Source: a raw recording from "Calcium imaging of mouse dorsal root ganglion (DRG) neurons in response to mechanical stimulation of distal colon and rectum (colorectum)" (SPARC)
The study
The authors keep mouse colorectum, spinal nerves and DRGs (T12 to S1) connected ex vivo in warm Krebs solution, stimulate the colorectum mechanically and then chemically, and image sensory neurons in the ganglia to map which respond and where they lie.

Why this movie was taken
It is one of many recordings, not chosen for its content. It shows the T13 ganglion of mouse 20200917 (saline group). By the file name, the stimulus is graded colorectal distension (steps from 15 to 60 mmHg); onset times are not recorded. "Lyr2" is not explained. VGLUT2 neurons express GCaMP6f (brighter when calcium rises); widefield. Only a small share of a ganglion's neurons serve the colon. Left: fluorescence, reduced in size. Right: same field, aligned, each spot's rise over baseline relative to its surroundings (black none, white 7%), lightly smoothed; it hides field-wide changes, and movement, focus shifts or debris can light it up. Rings or crescents during shifts are probably dust. One frame in 7 of 1225 was kept (175), so brief events can be missed. No time stamps (complete recordings of this series last about 30 to 35 s); scale unknown.

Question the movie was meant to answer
Do any neurons in this ganglion change calcium during colorectal distension, and if so which, where and when?

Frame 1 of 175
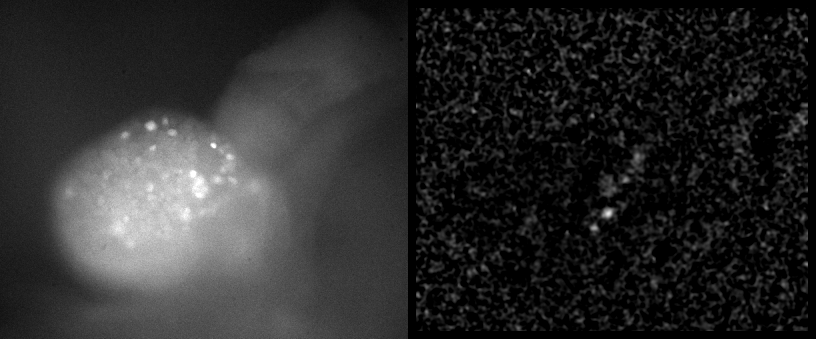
The T13 ganglion holds the cell bodies of sensory neurons whose axons run out through the spinal nerve, some probably to the colorectum, and centrally toward the spinal cord. In colon afferents generally, stretching the gut wall opens mechanically gated channels in the endings. If this triggers spikes, they reach the soma, where voltage-gated channels admit calcium and GCaMP6f brightens. Stepping distension from 15 to 60 mmHg therefore asks which neurons are recruited, and at what pressure; most somata here probably serve other tissues and should stay quiet.

At the start, many VGLUT2 somata are visible as discrete spots over the diffuse glow of deeper, out-of-focus tissue, with the brightest clustered on the side toward the dim nerve or root tissue. Their brightness alone does not mean firing, since it also depends on GCaMP6f expression, resting calcium and depth.

The change map shows one compact spot and a fainter neighbour close to that bright cluster, with weaker patches trailing toward the nerve side. One or two neurons may already have raised calcium, from spontaneous firing or a stimulus already under way, but slight tissue movement beside bright cells could produce the same signal. Elsewhere the ganglion shows only noise, so no widespread recruitment is evident.

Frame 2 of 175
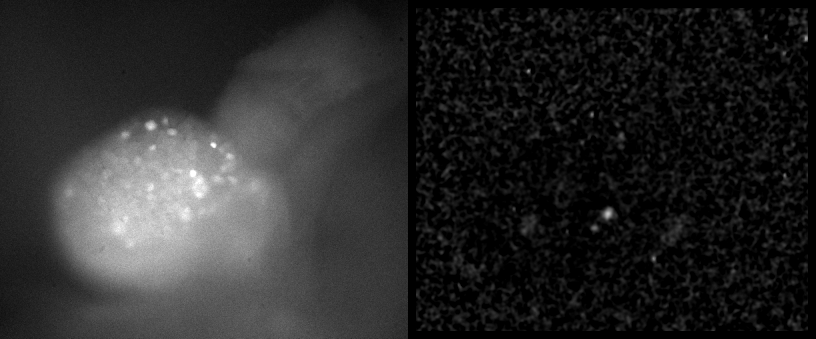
The best candidate neuron, just beside the bright somata on the nerve side, still holds raised calcium: its compact spot persists in the same place, and its smaller neighbour persists more weakly. The two kept frames are only about 0.2 s apart, if the recording lasted 30 to 35 s. Somatic calcium is cleared slowly enough by pumps and buffers that persistence over this time needs no new spikes. It makes random noise unlikely, but does not exclude a small lasting displacement or focus change.

The weaker patches over the bright cluster and toward the nerve have almost vanished together. Several neurons clearing calcium in unison this fast is less likely than the tissue shifting slightly, so those patches probably did not mark recruited cells. Faint, broad patches now appear elsewhere over the ganglion and at its edge; they lack the compact shape of a soma and probably reflect the same movement. No additional neuron is convincingly recruited.

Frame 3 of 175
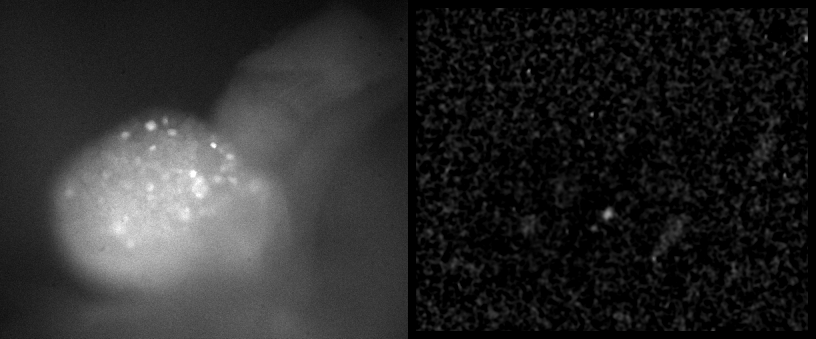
The candidate neuron beside the bright nerve-side somata is probably starting to clear its calcium. Its spot stays in place but is slightly dimmer, and its smaller neighbour has faded toward the noise. If both are cells, pumps and buffers are lowering calcium with little or no new firing to replace it. A modest fall over about 0.2 s suits a soma recovering from a burst that began before or at the start of the recording. The small drop is also what settling tissue would give, so one more step down does not settle it.

Movement is still under way: a faint band now runs lengthwise along the ganglion's nerve-side margin, and another diffuse patch appears out in the tissue beyond. Both are far larger than a soma and the first follows the tissue edge, as a slight shift would produce. No new neuron is recruited, and nothing yet ties the signal to distension.

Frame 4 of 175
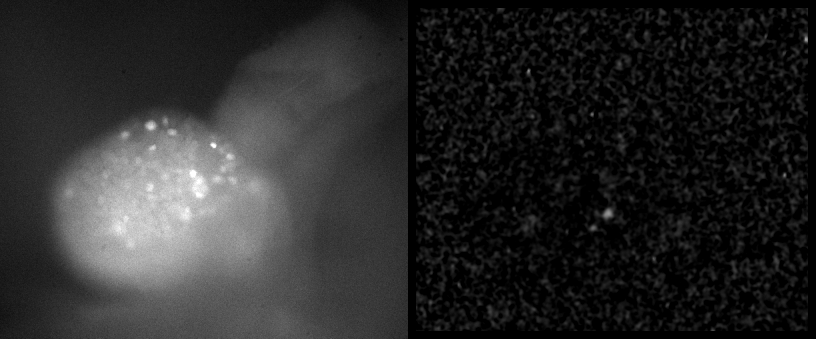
The candidate neuron beside the bright nerve-side somata still holds raised calcium but has dimmed, in ever smaller steps, in every frame since the start. A fall that slows as it proceeds suits a soma whose pumps and buffers are clearing calcium with little new entry.

Its smaller neighbour has stopped fading and may be slightly brighter. Its earlier drop was well above the noise, so that cell probably did clear some calcium; the tiny recovery now is no larger than noise and does not yet call for new spikes.

The band along the ganglion's nerve-side margin has almost gone within about 0.2 s, as has the patch in the tissue beyond, which supports passing movement rather than neuronal activity. The two compact spots outlast these shifts, which favours real somata over transient motion, though a lasting displacement remains possible. No other neuron has joined them, so there is still no sign of recruitment by distension.

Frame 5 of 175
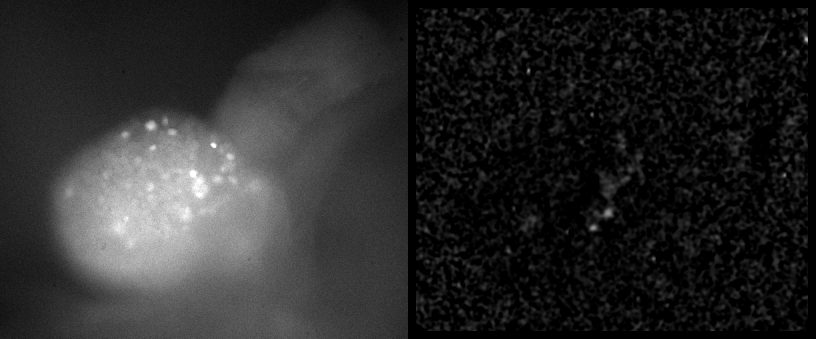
The two candidate somata now seem to be doing different things. The main one keeps dimming, as expected while it clears calcium, but its smaller neighbour has brightened clearly, to nearly twice its level two frames ago, so the two are almost equal. Calcium has probably begun to enter the neighbour again, through a few new spikes. Independent changes in spots so close together are hard to get from one tissue shift, which should move both alike, though the neighbour's brightening coincides with the return of a motion phase, so some of it could be optical.

The weak patches over the bright cluster, trailing along the somata toward the nerve, have returned much as in the first frame. They overlie cells that are already bright, where a small shift or refocusing would raise the signal in many at once, and a dark area flanks the largest patch. Synchronous firing in these neurons could also do this, but patches that come and go together within about 0.2 s suit repeated tissue movement better, perhaps passed along the attached nerve. No additional neuron stands out.

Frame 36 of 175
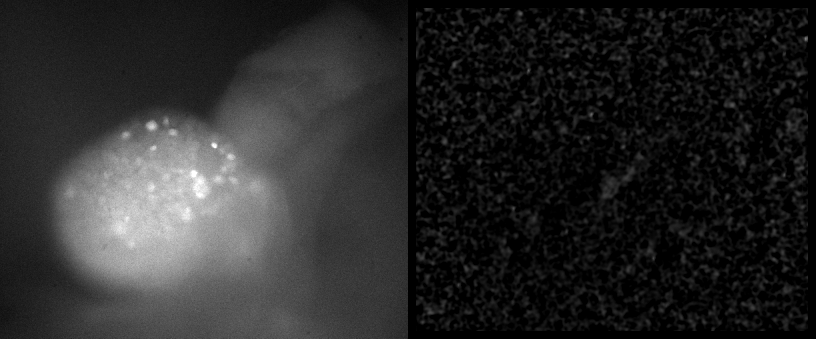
The neuron on the side of the ganglion away from the nerve has been active for most of these 5 to 6 s and is now clearing its calcium. A weak rise near frame 10 was followed by a plateau from about frame 18 to 33 with several peaks, which probably needed repeated spikes; the signal has since fallen to about a fifth of its peak.

The whole ganglion also slid toward the nerve side near frame 8, stayed there, and slid back near frame 32. That is 4 to 5 s, close to the 5-s pressure steps used in a similar preparation (PMC6513768), so the gut was probably being distended and pulling on the nerve. The neuron's rise began within about two frames of the slide and its fall began as the ganglion returned, which suits distension-driven firing. Its calcium kept climbing and peaking while the ganglion was held in place, so the displacement alone explains it poorly.

The nerve-side pair has cleared. The smaller soma peaked near frame 9 and was low by about frame 25; the main one faded smoothly over the same time, straight through the slide, which favours calcium removal over settling tissue. The patches over the bright cluster still come and go with movement.

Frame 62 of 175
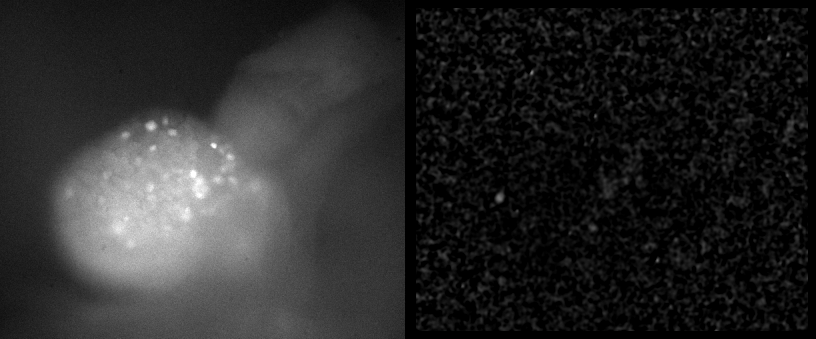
The neuron away from the nerve has fired strongly again, and the smaller soma of the nerve-side pair has joined it. After nearly emptying by frame 40, the first neuron rose from about frame 41 and held a high plateau with several peaks, the largest near frame 57; over the last 0.7 s it has dropped to about half, with a slight upturn now. The ganglion slid toward the nerve a second time just before, near frame 40, and is still there. A second rise within about two frames of a second slide strengthens the case that this neuron is driven by distension. Its fall while the ganglion stays put shows a drop in firing rather than a lost view of the cell.

The smaller nerve-side soma lit abruptly near frame 53, held for about 1 s, and has fallen to less than half. It occupies exactly the site of the fainter spot seen at the start, so this is a second burst of that cell. It fired more than 2 s into the slide, so it is less clearly tied to the stimulus; late recruitment and chance firing both fit. Its larger neighbour stayed quiet, so the two do not always fire together. The patches over the bright cluster came and went meanwhile and do not explain these spots.

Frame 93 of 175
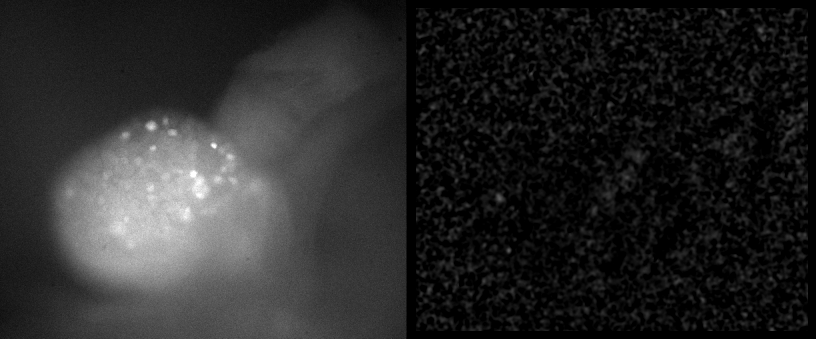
The neuron away from the nerve is responding again, but more weakly and in shorter bursts. It peaked once more near frame 64, then lost calcium steadily as the ganglion slid back. When the ganglion slid toward the nerve a third time, near frame 73, the neuron rose within about two frames, peaked near frame 76 and had emptied by about frame 85. It fired again near frame 91, still within the same displacement, and is now dimming. A fast rise and slower fall suit calcium entering through voltage-gated channels during one or a few spikes, then being pumped and buffered away. Both bursts came and went while the ganglion held its new position, so the displacement itself does not make the spot.

Three rises at three displacements suggest that distension drives this cell. The earlier plateaus have given way to two brief, smaller bursts with silence between, as an adapting or fatiguing afferent would show. In mice, splanchnic muscular afferents, whose somata lie at this thoracolumbar level, adapt faster to maintained distension than pelvic ones (PMC6288476), though this cell's class is unknown.

The smaller nerve-side soma finished clearing its calcium and did not join in, so it does not follow each displacement.

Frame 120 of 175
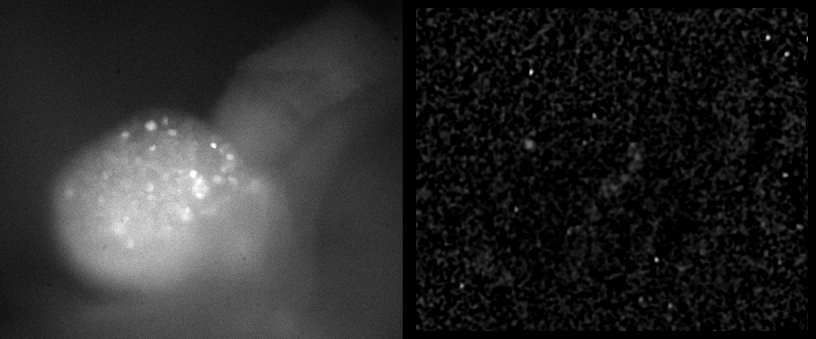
A different soma has probably begun to admit calcium, while the repeatedly active neuron has fallen silent. The new one lies among the somata along the ganglion's outer margin, away from the nerve and well separated from that cell. It rose near frame 112, peaked near frame 114, dipped, and has been brightening in place for about the last half second. Two peaks suit two groups of spikes adding calcium faster than pumps remove it.

The ganglion slid back near frame 97 and toward the nerve a fourth time near frame 105, where it remains. The tiny, sharp points scattered over and beyond the ganglion appeared with this slide and stay almost constant; they are probably dust left behind by the alignment, not recruited neurons. The marginal soma rose more than 1 s after the slide was complete, with the ganglion then nearly still, so displacement alone explains it poorly, though slow refocusing cannot be excluded. If each slide marks a pressure step, this cell may have a higher threshold than the first.

The neuron that rose with the three earlier slides cleared its calcium by about frame 100 and has not answered the fourth. Adaptation, fatigue or a small loss of focus could each silence it.

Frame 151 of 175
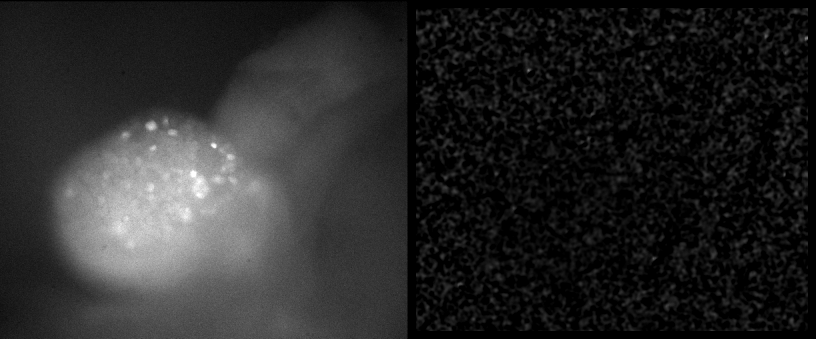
The neuron on the outer margin has cleared its calcium, leaving no soma with a convincing rise. It peaked near frame 121 and fell almost to the noise within three kept frames, about 0.6 s, as expected when firing stops and pumps and buffers empty the soma. The ganglion was still held in its shifted position then, and slid back only from about frame 130, more than 1 s later. The spot therefore did not vanish because the displacement ended, which makes real activity more likely than refocusing; the fall was quicker than in the repeatedly active cell, so some doubt remains.

The fourth displacement lasted 4 to 5 s, like those before it. The repeatedly active neuron stayed quiet throughout, and the nerve-side pair did not respond either. If the displacement marks the last pressure step, distension at that level recruited at most one visible soma in this ganglion. Since then the ganglion has drifted slowly back without settling exactly where it was, and no rebound firing has followed.

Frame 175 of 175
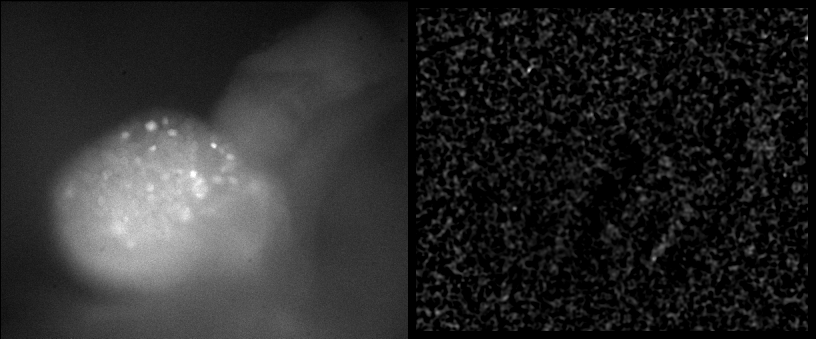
The sampled somata remain near their calcium baseline at the end of the recording, about 4 to 5 s later. No compact, soma-sized rise stands out at the repeatedly active cell, the marginal cell or either nerve-side soma, and no new neuron has joined them. Brief firing between the kept frames could have been missed.

The ganglion itself is still moving. A faint band along its nerve-side margin appears, vanishes and returns within one motion cycle, while the area over the bright somata goes dark rather than bright. A band that follows the tissue edge and recurs this way suits displacement, not calcium entry. It also drifts slowly, but makes no further slide toward the nerve like the four earlier ones.

The quiet fits a stimulus that has ended. The cell away from the nerve is the best supported responder, because it rose with three of the four displacements and held two multi-second plateaus before weakening. The smaller nerve-side soma and the marginal cell also fired, but were not locked to the displacements. Without a pressure record, distension as the driver remains an inference.

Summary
Stretch can open mechanically gated channels in colon afferent endings; resulting spikes raise calcium in T13 somata. Times assume 0.17–0.2 s per kept frame.

The whole ganglion slid toward the nerve side four times and held there: about frames 8–31, 40–64, 73–95 and 105–130, each 4–5 s. These probably mark the four pressure steps; 5-s steps were used in a similar preparation (PMC6513768).

One neuron, on the side away from the nerve, followed the first three. Its calcium rose within about two frames of each slide: a plateau at frames 18–33, a larger one at 42–66, then two short bursts peaking near 76 and 92. It stayed silent during the fourth.

Two adjacent somata near the bright nerve-side cluster were raised at the start. The larger only cleared its calcium. The smaller rose again to frame 9, cleared, and fired a second burst at frames 53–59. A soma on the outer margin was raised at frames 112–123. Most somata showed no detectable change.

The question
Yes, a few neurons changed calcium during the probable distension steps. The cell away from the nerve is the clearest and probably distension-driven: its firing starts with three slides and the plateaus fall when the first two end, while its peaks within each displacement rule out movement as the source. A second recording of this ganglion (Lyr1) shows four displacements at the same times and the same cell rising at every one, only briefly at the fourth, though it also fired between the third and fourth.

The smaller nerve-side cell fired for real but is not locked to the steps, and in Lyr1 it peaked between two of them. The larger one was raised only before the first slide, so it may have been spontaneously active. The marginal cell rose and fell entirely within the fourth displacement while the tissue held still, so refocusing is unlikely, but it fired once and Lyr1 shows no matching event.

Pressure was not recorded, so step identity and level are inferred. Nothing labels colon afferents here, and pulling on the nerve could itself excite cells.

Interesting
1. The best responder weakened across steps that should have grown stronger: long plateaus, then short bursts, then silence. This suits adaptation or fatigue; in mice, splanchnic muscular afferents adapt faster than pelvic ones (PMC6288476). I am confident of the pattern, not its cause; focus may contribute. Repeated distensions in random order, with pressure traces, would separate these.

2. The two nerve-side somata were raised together at first, yet the smaller later fired alone. This argues against strong coupling between them. Colonic inflammation increases coupling among satellite glia and between neurons (PMC4602093), but this mouse was in the saline group. Longer baselines and gap-junction blockers would test it.

3. The marginal cell fired only in the fourth displacement, more than 1 s after it began. It could be a high-threshold afferent, or a chance burst. Confidence is low. Repeating the highest pressure, gently pulling the nerve without distension, and cutting the colonic nerves would distinguish threshold, traction and spontaneous firing.

